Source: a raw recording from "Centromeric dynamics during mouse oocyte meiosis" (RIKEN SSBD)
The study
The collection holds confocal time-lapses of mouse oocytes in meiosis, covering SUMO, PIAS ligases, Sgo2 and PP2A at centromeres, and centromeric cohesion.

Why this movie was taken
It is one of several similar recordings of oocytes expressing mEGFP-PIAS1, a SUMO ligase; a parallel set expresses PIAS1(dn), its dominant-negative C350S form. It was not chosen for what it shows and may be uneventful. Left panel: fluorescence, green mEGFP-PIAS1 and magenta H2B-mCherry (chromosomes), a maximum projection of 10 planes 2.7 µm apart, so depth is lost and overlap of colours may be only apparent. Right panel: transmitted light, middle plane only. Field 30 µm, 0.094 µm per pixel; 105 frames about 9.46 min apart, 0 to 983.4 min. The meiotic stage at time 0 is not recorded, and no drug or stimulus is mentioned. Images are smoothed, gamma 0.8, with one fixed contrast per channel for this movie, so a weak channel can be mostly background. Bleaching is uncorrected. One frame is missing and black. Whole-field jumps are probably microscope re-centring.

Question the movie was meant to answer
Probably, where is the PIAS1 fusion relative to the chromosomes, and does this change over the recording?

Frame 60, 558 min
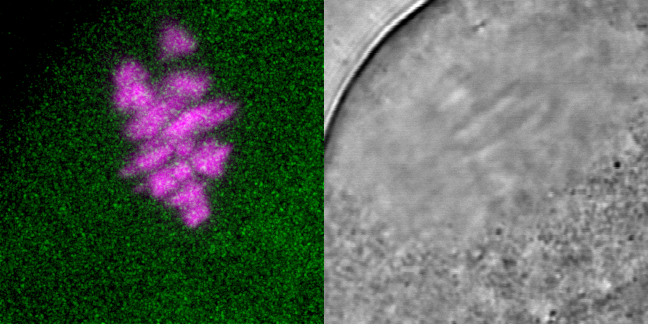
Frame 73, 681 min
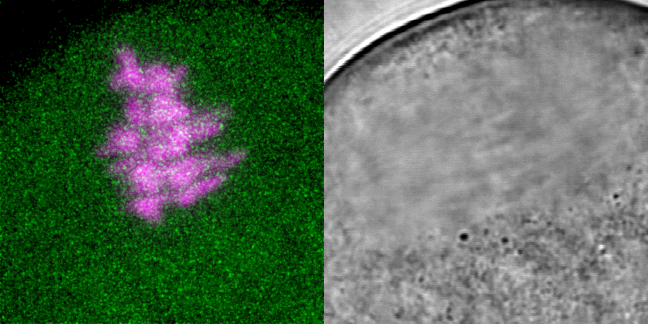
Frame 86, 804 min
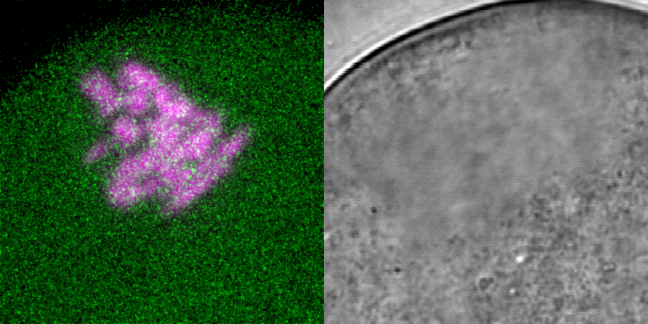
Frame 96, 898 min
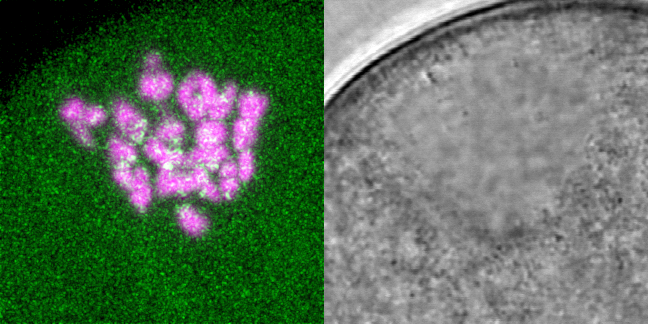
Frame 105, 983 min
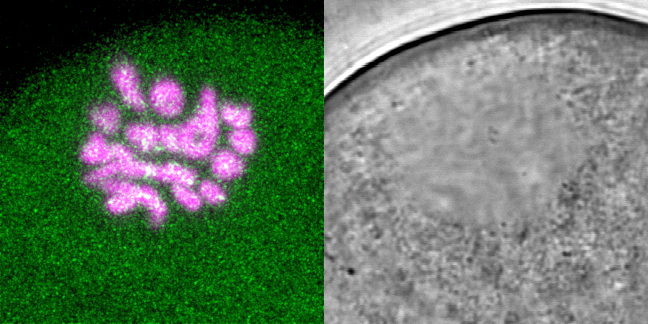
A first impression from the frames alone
Late bright PIAS1 specks sit at junctions and gaps between bivalents rather than as paired centromeric dots. In the close-ups, bright PIAS1 specks lie between or at touching edges of central bodies, most clearly at 898-927 min and still at 955-983 min. They are less evident on isolated bivalents at the disc edge. This does not look like one pair of centromeres per bivalent. Inference: they could be clustered centromeres of neighbouring bivalents, SUMO-rich assemblies between chromosomes (worm oocytes have SUMO-containing ring complexes around bivalents), or PIAS1 condensates trapped in the spindle. Such junction material would be a different location from the centromere question asked.

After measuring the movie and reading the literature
Late PIAS1 specks show no preference for gaps
Bright specks of a SUMO-attaching enzyme really do appear on the chromosomes late in this mouse egg cell, but they are no more common in the gaps between chromosomes than randomly placed specks would be; in one sister egg seen from the side, about half sit at the pole-facing chromosome ends, which could not be shown in this egg.

In meiosis I each bivalent lies along the spindle with its centromeres towards opposite poles; in the telocentric mouse these are the pole-facing tips (established). The first reader saw late PIAS1 specks at gaps between bivalents and proposed clustered centromeres, inter-chromosomal assemblies or condensates.

What came out against readings, first. The gap claim fails: 49 of 134 specks lie at gaps, versus 41% of recovered injected specks; observed exceeds injected in 9 of 18 frames, with a difference interval of -9 to +9 points. My own alternative, pole-facing tips, is not shown in this oocyte: 5 of 26 specks before the disc opened, equal to injected. Absence in the two dominant-negative movies is not a valid negative: only 15 of 795 and 2 of 600 injected specks were recovered. Late onset is partly detectability: 14% recovery early, 36% late.

What is seen. Specks exceed noise (16.4 per frame against 1.5 simulated), persist weakly (six of seven neighbour pairs), and favour the projected disc centre (26 versus 16 px from the edge). They lie over bright H2B rather than in empty gaps (2% off H2B versus 23%). Specks also occur in the three other wild-type movies opened, one of these by eye only.

In L6, seen from the side, 63 of 131 specks are at the axial tips versus 16% injected, above chance in 10 of 10 frames (images). In L14 specks move inward as the plate opens into a disc. I infer, at about 55%, that L14 specks are the same pole-facing ends seen nearly along the spindle. Patchy chromatin enrichment with overlapping bodies is the main rival, about 30%. Centromere identity, plate rotation and mechanism are untested; they need z-planes and a centromere marker.

Could the data form have made the finding? Yes, in part. A maximum projection of 10 planes 2.7 µm apart puts ends from other depths over boundaries between bodies and makes overlaps bright; this suffices for the junction impression. Smoothing and rising green make late specks easier to see. Neither noise nor projection alone explains the L6 tip excess.

The source was not read; the likely paper, Ding et al. 2018, is known only from PMC12436617, which cites PIAS for pericentromeric cohesin maintenance after anaphase I. The nearest opened paper, PMC5222697, puts a worm PIAS at the midbivalent. What might be new is PIAS1 at chromosome ends without seen anaphase, in one oocyte, with specks in a second. The finding as posed is mostly ordinary.

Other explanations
1. Patchy PIAS1 over chromatin or bivalent axes, with bright spots where bodies overlap in the maximum projection: about 30%. For: specks follow high H2B (0.71 versus 0.48), green covers whole bodies, and L14 fails the tip test. Against: excess remains after H2B-proportional green is removed; L6 favours tips in 10 of 10 frames.
2. True inter-bivalent or mid-bivalent SUMO assembly: about 6%. For: worm PIAS GEI-17 is at the midbivalent; some junction specks by eye; the interval still allows an excess up to 9 points. Against: 49 of 134, no excess; L6 tips.
3. Free condensates trapped in the spindle: about 4%. For: L8 has an off-chromosome green patch in frames 71-74 and 43% of its post-anaphase specks lie off H2B. Against: 2% off H2B in L14, versus 23% injected.
4. Shot noise or display scaling: about 5%. For: weak persistence, detectability rising with green. Against: 16.4 versus 1.5 per frame; six of seven neighbour pairs correlated. The dn movies no longer count against this rival.

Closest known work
Nearest opened: PMC5222697 (passages): worm oocyte PIAS GEI-17 and SUMO in the midbivalent ring complex. Same: a PIAS ligase concentrated on meiotic bivalents. Differs: midbivalent, holocentric chromosomes; here no gap excess, and tips in L6.
PMC12436617 (opened, passages): cites Ding 2018 on PIAS and pericentromeric cohesin after anaphase I. Same: PIAS, pericentromere, mouse oocyte. Differs: no PIAS1 localisation in the passages read.
PMC9194678 (opened, passages): SUMO at pericentromeric heterochromatin in mouse oocytes. Differs: SUMO and PML, not PIAS1; fixed cells.
PMC1762334 (opened, passages): human PIASgamma and centromeric topoisomerase II. Differs: other ligase, mitosis.
PMC8013787 (opened, passages): meiosis II cohesin deprotection; nothing on PIAS in the passages returned.
PMC6679583, PMC11496499 (search entries only, not opened).
Ding et al. 2018: no PMC id found, not opened; cannot be compared.
Left as new: only PIAS1 specks at pole-facing ends in one oocyte without seen anaphase, unless Ding 2018 already shows it.

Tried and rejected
A check's location test (H2B Hessian, simulated null) was replaced by the injection control of a check, because its detector scales with local green and its null produced 13.9 peaks per frame in L8. Its L14 result pointed the same way (valley fraction 30% versus 67% of the region). 'Absent in dn' was withdrawn: injected specks are almost unrecoverable there. 'L14 specks are at tips' was tested and not supported (5 of 26). L14 axial profile in frames 70-83 favours the middle, but precedes onset. Single specks were not tracked. L8 counts are already 1-2.5 per frame in frames 50-61, before the jump at 62-65, so onset is not perfectly sharp. Late L8 and L24 frames were not used, as the field followed the polar body or edge.

